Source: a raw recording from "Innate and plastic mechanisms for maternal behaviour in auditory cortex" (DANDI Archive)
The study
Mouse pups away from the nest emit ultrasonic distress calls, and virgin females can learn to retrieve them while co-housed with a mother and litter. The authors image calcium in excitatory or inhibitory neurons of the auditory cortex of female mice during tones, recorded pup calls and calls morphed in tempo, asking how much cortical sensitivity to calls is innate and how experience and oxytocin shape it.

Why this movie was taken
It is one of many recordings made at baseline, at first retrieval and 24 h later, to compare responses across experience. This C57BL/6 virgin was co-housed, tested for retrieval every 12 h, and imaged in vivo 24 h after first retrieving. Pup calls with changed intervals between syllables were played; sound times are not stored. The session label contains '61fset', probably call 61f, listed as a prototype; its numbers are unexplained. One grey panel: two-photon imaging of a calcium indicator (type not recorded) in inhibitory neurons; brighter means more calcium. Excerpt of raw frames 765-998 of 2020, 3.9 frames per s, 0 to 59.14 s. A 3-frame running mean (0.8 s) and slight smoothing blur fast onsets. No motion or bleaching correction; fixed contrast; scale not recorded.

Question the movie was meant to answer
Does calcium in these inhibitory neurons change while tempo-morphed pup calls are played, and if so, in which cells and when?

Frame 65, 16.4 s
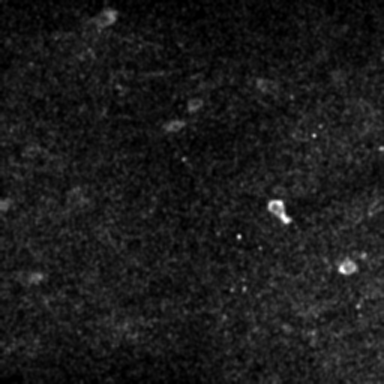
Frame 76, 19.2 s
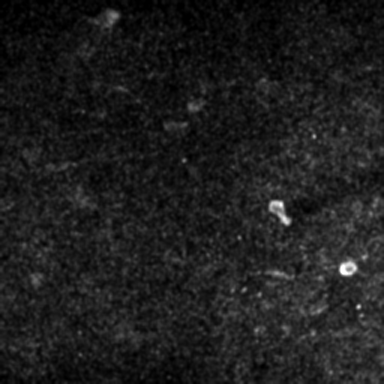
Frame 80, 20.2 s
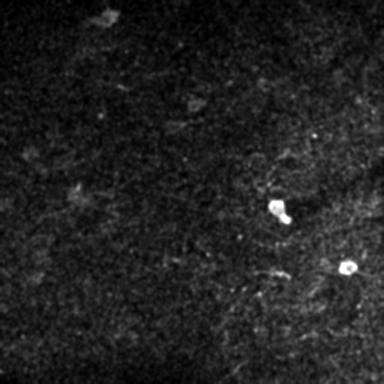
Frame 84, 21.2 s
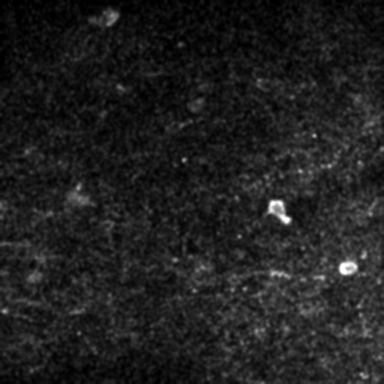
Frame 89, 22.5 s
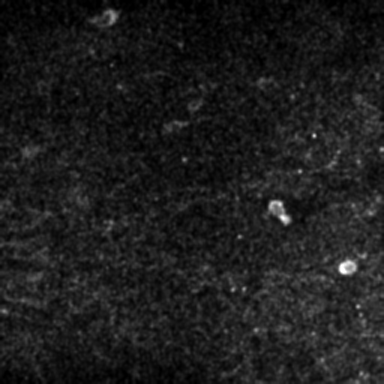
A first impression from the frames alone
Two dim inhibitory neurons repeatedly become active together while the bright pair does not follow. Frames: the oval and truncated somata brighten together near 15-17, 25-27, 30.2, 43 and 55.6-56.6 s, and are nearly absent between events. The oval soma keeps its outline. The earlier notes give a correlation of 0.81 for this pair and 0.32 for the two bright neurons. A depth check also favours calcium: the beaded neurite beside the rounded cell is visible at 16.9, 30.2 and 56.6 s, when the oval cell is active, but also at 49.2 s, when it is faint. Knowledge: cortical interneurons of one subtype often share input and can be electrically coupled. Inference: these may be subtype partners or co-tuned to one class of call, forming a small ensemble separate from the two bright cells.

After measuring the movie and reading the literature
Two faint inhibitory neurons brighten together
In one minute of recording from a mouse's hearing cortex, two dim inhibitory nerve cells became active together in three of the four clear events of each cell, more tightly than any other pair measured, but other cells often joined in and such matched pairs are already known among inhibitory neurons.

What could not be tested comes first. Sound times are not stored, cell types are unknown, only 59 s of the recording was supplied, and the same mouse's other movies show a different field. So whether these two cells are subtype partners, co-tuned to a call, coupled, or stably paired cannot be told.

What is seen: two dim somata, one oval and one cut by the border, correlate at 0.80, the highest of 78 pairs among 13 hand-drawn cells (median 0.14; bright pair 0.35). Because the pair was picked as the best, I compared it with the best of 78 pairs in surrogates: none of 5000 block shuffles or 5000 phase randomisations reached 0.80. Rises at 25, 30 and 43 s agree within a quarter second.

The count is smaller than reported. Of five listed events, three are strong in both cells. By a fixed rule each cell has four events and shares three. At 43 s the oval cell is weak; at 56 s the edge cell lags by two seconds. Outside events the correlation is 0.21. Nor is the pair exclusive: a fusiform cell overlaps three of four oval and four of four edge-cell events, and the bright pear cell joins at 25 s. An 'ensemble separate from the bright cells' is therefore not shown.

Could the optics do it? Focus does vary. But regressing up to 30 background components leaves at least 0.65, and background does not predict either cell, though it predicts another structure well; that the latter marks depth is my assumption. Border discs reach only 0.24. Averaging did not create it: every third frame gives 0.79-0.81. Excerpting cannot make cells coincide, but may flatter the pair. I put shared calcium activity at about 85%, driven by an unknown common input that also reaches other cells.

Comparably tight pairs appear in two of five other movies, one from a pup-naive female, so nothing links this to retrieval; that comparison used automatic ROIs and unequal averaging.

The source paper could not be opened; its abstract concerns interval tuning. The nearest paper opened, PMC6557841, reports mean within-type correlations of 0.56 for PV, about 0.3 for VIP and one SST group, and near zero for another, in visual cortex; PMC9279161 finds like-type inhibitory cells more correlated than unlike ones. What is left as new is one unidentified auditory-cortex pair. Modest interest.

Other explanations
(1) Common axial motion, about 8%. Depth changes do occur (horizontal neurites in frames 50 and 85). Against: regression and prediction above; those two frames do not brighten the pair. Not excluded: a tilt that moves only these cells without changing measured background.
(2) Edge or lateral shift, about 3%: shifts at most 1.1 px; 41 left-border control discs r at most 0.24; random discs at most 0.46, 95% below 0.24.
(3) Neuropil or global signal, about 2%: partial r given all other cells, neuropil and global 0.67.
(4) Chance among 78 pairs, about 2%: selection-corrected surrogates, a check. That excludes chance in this minute, not a temporary pairing.
(5) Subtype partners or gap-junction coupling: untested; 3.9 Hz with 0.8 s averaging cannot resolve coupling and no staining exists.
(6) A small ensemble of just these two: came out against, since the fusiform cell overlaps 3 of 4 oval and 4 of 4 edge-cell events, though its overall r is only 0.37 and 0.46.

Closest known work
Nearest: PMC6557841 (opened), awake mouse V1 L2/3 two-photon calcium: mean within-type correlation PV 0.56, VIP 0.28, one SST group 0.31, another 0.02; PV strong within 200 um. Same: strongly correlated interneurons beside uncoupled ones. Differs: V1, spontaneous activity, identified types. Left as new: only one unidentified auditory-cortex pair in one retrieving female.
PMC9279161 (opened): V1 inhibitory cells of one subclass, type or subtype correlate more than across groups. Same: mixed inhibitory imaging. Differs: grey screen, transcriptomic identity.
PMC8387235 (opened, keyword passages only): co-housing and oxytocin; no interneuron pair analysis in those passages.
PMC13321355 (opened, keyword passages only): brain-wide c-Fos to pup calls; no cell-pair synchrony in those passages.
PMC6968873 (not opened): correlated spontaneous activity in mouse auditory cortex.

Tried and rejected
Could not be run: alignment to sounds (times not stored); cell typing; the rest of the recording (only this excerpt supplied); following the same cells (other field). Run, and did not remove the correlation: background/depth regression, blocked prediction, lateral shift, border discs, neuropil and global regression, high-pass (0.66-0.79), dropping each event (0.74-0.84), selection-corrected surrogates. Run, and came out against the first reader: exclusivity of the pair and the five-event count. Automatic detection missed the edge soma, so the main pair uses hand-drawn ROIs. The edge object is cut off, so its identity as a soma is judged from its visible part. Raw processing: every third frame, which removes overlap of the 3-frame mean, still gives 0.79-0.81, so averaging did not create it; gamma was inverted with 0.02% of pixels saturated; excerpting could have selected a favourable minute and limits how stable the pairing can be said to be. The reader's neurite-based depth check was not quantified.

